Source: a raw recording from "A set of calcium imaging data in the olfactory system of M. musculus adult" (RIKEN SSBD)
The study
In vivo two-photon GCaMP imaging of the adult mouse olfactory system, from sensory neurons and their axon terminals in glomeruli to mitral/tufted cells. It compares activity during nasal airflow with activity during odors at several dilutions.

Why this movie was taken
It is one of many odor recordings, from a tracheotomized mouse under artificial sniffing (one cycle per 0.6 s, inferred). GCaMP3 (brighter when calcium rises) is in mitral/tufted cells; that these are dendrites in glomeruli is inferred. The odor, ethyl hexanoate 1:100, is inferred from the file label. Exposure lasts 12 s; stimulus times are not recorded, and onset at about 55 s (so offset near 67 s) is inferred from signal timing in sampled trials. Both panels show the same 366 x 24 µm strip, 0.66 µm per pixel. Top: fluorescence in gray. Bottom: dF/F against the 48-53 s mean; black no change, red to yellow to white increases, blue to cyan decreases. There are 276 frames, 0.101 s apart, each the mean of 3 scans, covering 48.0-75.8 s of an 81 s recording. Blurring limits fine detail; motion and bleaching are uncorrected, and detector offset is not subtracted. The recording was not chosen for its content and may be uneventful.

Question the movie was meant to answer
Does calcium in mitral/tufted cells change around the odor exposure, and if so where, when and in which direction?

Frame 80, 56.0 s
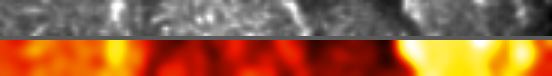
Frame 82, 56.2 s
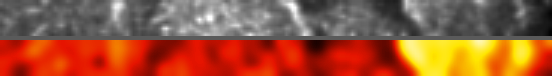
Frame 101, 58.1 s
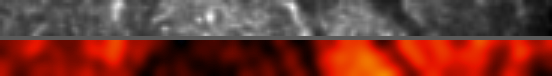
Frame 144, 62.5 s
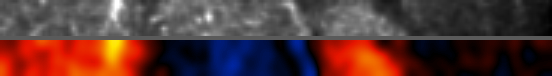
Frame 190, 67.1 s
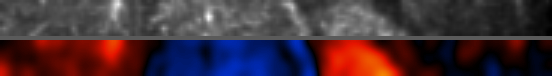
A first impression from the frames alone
One territory builds up over 1-2 s, holds a plateau with little sniff rhythm, and outlasts odor by more than 1 s. Seen: this neuropil gained only about 5% while its neighbors were already strongly active. It reached about 50% by 57.6 s and held 30-55% with weak sniff modulation. At 67.8 s it was still strongly active although the near side had returned to baseline, and it reached its mean only near 70 s. The near side rises and clears within each 0.6 s sniff and is back at baseline by about 67.4 s, so GCaMP3 kinetics alone cannot explain the plateau. Inference: the dendrites may integrate input slowly (external tufted recruitment, recurrent or persistent firing), receive lingering odorant through a high-affinity receptor, or have unusually slow calcium clearance. A sniff-driven input turned into a steady output within about 100 µm of phasic neighbors would be a notable transformation.

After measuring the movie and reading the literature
One glomerulus responds slowly and outlasts the odor
In one mouse smelling a fruity ester, one patch of the olfactory bulb lights up later than its neighbors, barely follows the sniffs, brightens again in most of its area when the odor ends, and stays lit for about three more seconds, in all four repeats examined.

Three odor-responding neighbors in this strip keep three different times. The near side follows each 0.6 s sniff; the far glomerulus surges and adapts; the middle territory starts late, climbs for one to two seconds, hardly follows the sniffs and outlasts the odor. The first reader saw this correctly. It occurs in 4 of 4 trials, but in one territory, one animal and one odor.

The cause is untested: no sensory terminals, blank trials, dilutions or odor trace were available.

In this movie the territory had gained 3% when near and far had gained 33% and 70%, and reached 50% by 57.4-58 s. Sniff modulation was about 5% against 19-20% on the near side, and in 3 of 4 trials no more than its own pre-odor modulation. After odor end the near side was quiet in 0.3-0.4 s; the territory took about 3 s.

The 'plateau' actually sags, and the tail is not a simple decay. At odor end the core rises by 9-22% in 4 of 4 trials, above every placement in the same trial's plateau. The rise is not clear at the left edge in 3 of 4 trials, and the window was chosen after seeing traces, although 15 of 15 window and ROI combinations away from that edge agree.

A rise excludes passive calcium decay as the sole cause. A low-pass of the near signal fits the rest moderately (R2 0.51-0.80) but predicts a fall at offset. Rapid plateau falls exceed noise only modestly. Residual odor with a monotonic response also fails to predict a rise. A hand-over to the far glomerulus is not supported: covariation is inconsistent and the far side crosses zero first in 3 of 4 trials.

Display and excerpting are unlikely to produce the result: averaging three scans blurs only 0.1 s, the excerpt spans onset and offset, and neighbors processed identically differ. Blur mixes borders, axial motion is unmeasured, and the undershoot may include baseline drift, since the large territory sinks too.

The best account is a tonic, slowly building drive, probably present upstream, partly restrained during odor. Glutamate imaging already shows facilitating, tonic and prolonged input beside sniff-locked glomeruli, with coupling lost at high ester concentration. Slow and OFF responses are also in print. What is left is one rebound on a slow response. The source paper was unreadable; the label 'Fig5-S5' suggests these trials were plotted.

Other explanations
1. Slow calcium clearance or indicator kinetics alone (about 3%). FOR: a low-pass of the near signal (tau 1.4-1.7 s) fits with R2 0.51-0.80, better than nothing. AGAINST: it predicts 29-37% at +0.6-1.2 s, falling from 50-68%; observed 52-60%, and a passive decay cannot rise (4/4). Caveat: the near signal is only an assumed input. Plateau falls of 26-30% in 0.35 s exceed the largest baseline fall scaled for shot noise (18-24%) only modestly, so fast clearance is suggestive, not shown.
2. Lingering odorant, monotonic readout (about 17%). FOR: tail, sniff frequency in 3 of 4 tails. AGAINST: rise at offset; near stops in 0.3-0.4 s.
3. Intrabulbar persistent firing or external tufted recruitment (about 20%). FOR: buildup and tail. AGAINST: does not itself predict a rise at offset; untested.
4. Pure release from lateral inhibition (about 8%). FOR: far goes quiet as the rebound starts. AGAINST: 3 s of activity needs excitation; inconsistent covariation; crossing order.
5. Motion, focus, bleaching or display (<2%). AGAINST: neighbors do not rebound; sharp border; 4/4. Axial movement cannot be measured. The post-odor undershoot is less secure: the large territory also sinks to about -15%, so slow drift of baseline may contribute.

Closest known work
PMC8059884 (opened; nearest): glutamate input onto mitral/tufted dendrites in mouse. Same: facilitating rises, tonic signals beside sniff-coupled glomeruli, prolonged return after offset, reproducible, less coherence at high concentration, especially esters; calcium follows glutamate. Differs: 2-4 s odors in the parts read; no offset rebound there. Left as new: the rebound on top of a slow ON response in one glomerular territory.
PMC4219419 (opened, passages): slow-rise/slow-decay and delayed responses to long odors; occasional mitral off-responses. Differs: cell bodies, not sniff-resolved.
PMC3578271 (opened, passages): 2% of responding glomerular regions and 3% of juxtaglomerular cells show OFF responses. Differs: OFF only, not mitral/tufted GCaMP.
PMC6397952 (opened, passages): mitral/tufted responses to concentration decrements. Differs: spikes per sniff.
Abstract only: PMC6597857, PMC3610170, PMC7378796. Opened for offset terms, no match: PMC11908152, PMC13646270. Patterson 2013 (afterimage) and Matsumoto 2009 (persistent discharge): references in a check only; PMC3761593 unavailable.

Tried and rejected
Low-pass of the phasic neighbor: fails at offset in 4/4. Display saturation: none in the plateau. Drift: small, no jump. Whole-field brightness: neighbors do not rebound. Push-pull with the far glomerulus: covariation inconsistent, and far crosses zero at +2.63, +3.23, +2.53, +2.93 s against territory +3.23, +2.93, +3.13, +3.13 s, before it in 3 of 4. Rebound as a property of the whole territory: narrowed, left edge fails in 3 of 4. Fast falls as proof of fast clearance: weakened by noise scaling. Strict absence of rhythm: rejected in 3 of 4 tails. A check stopped on a script error; rerun as a check.

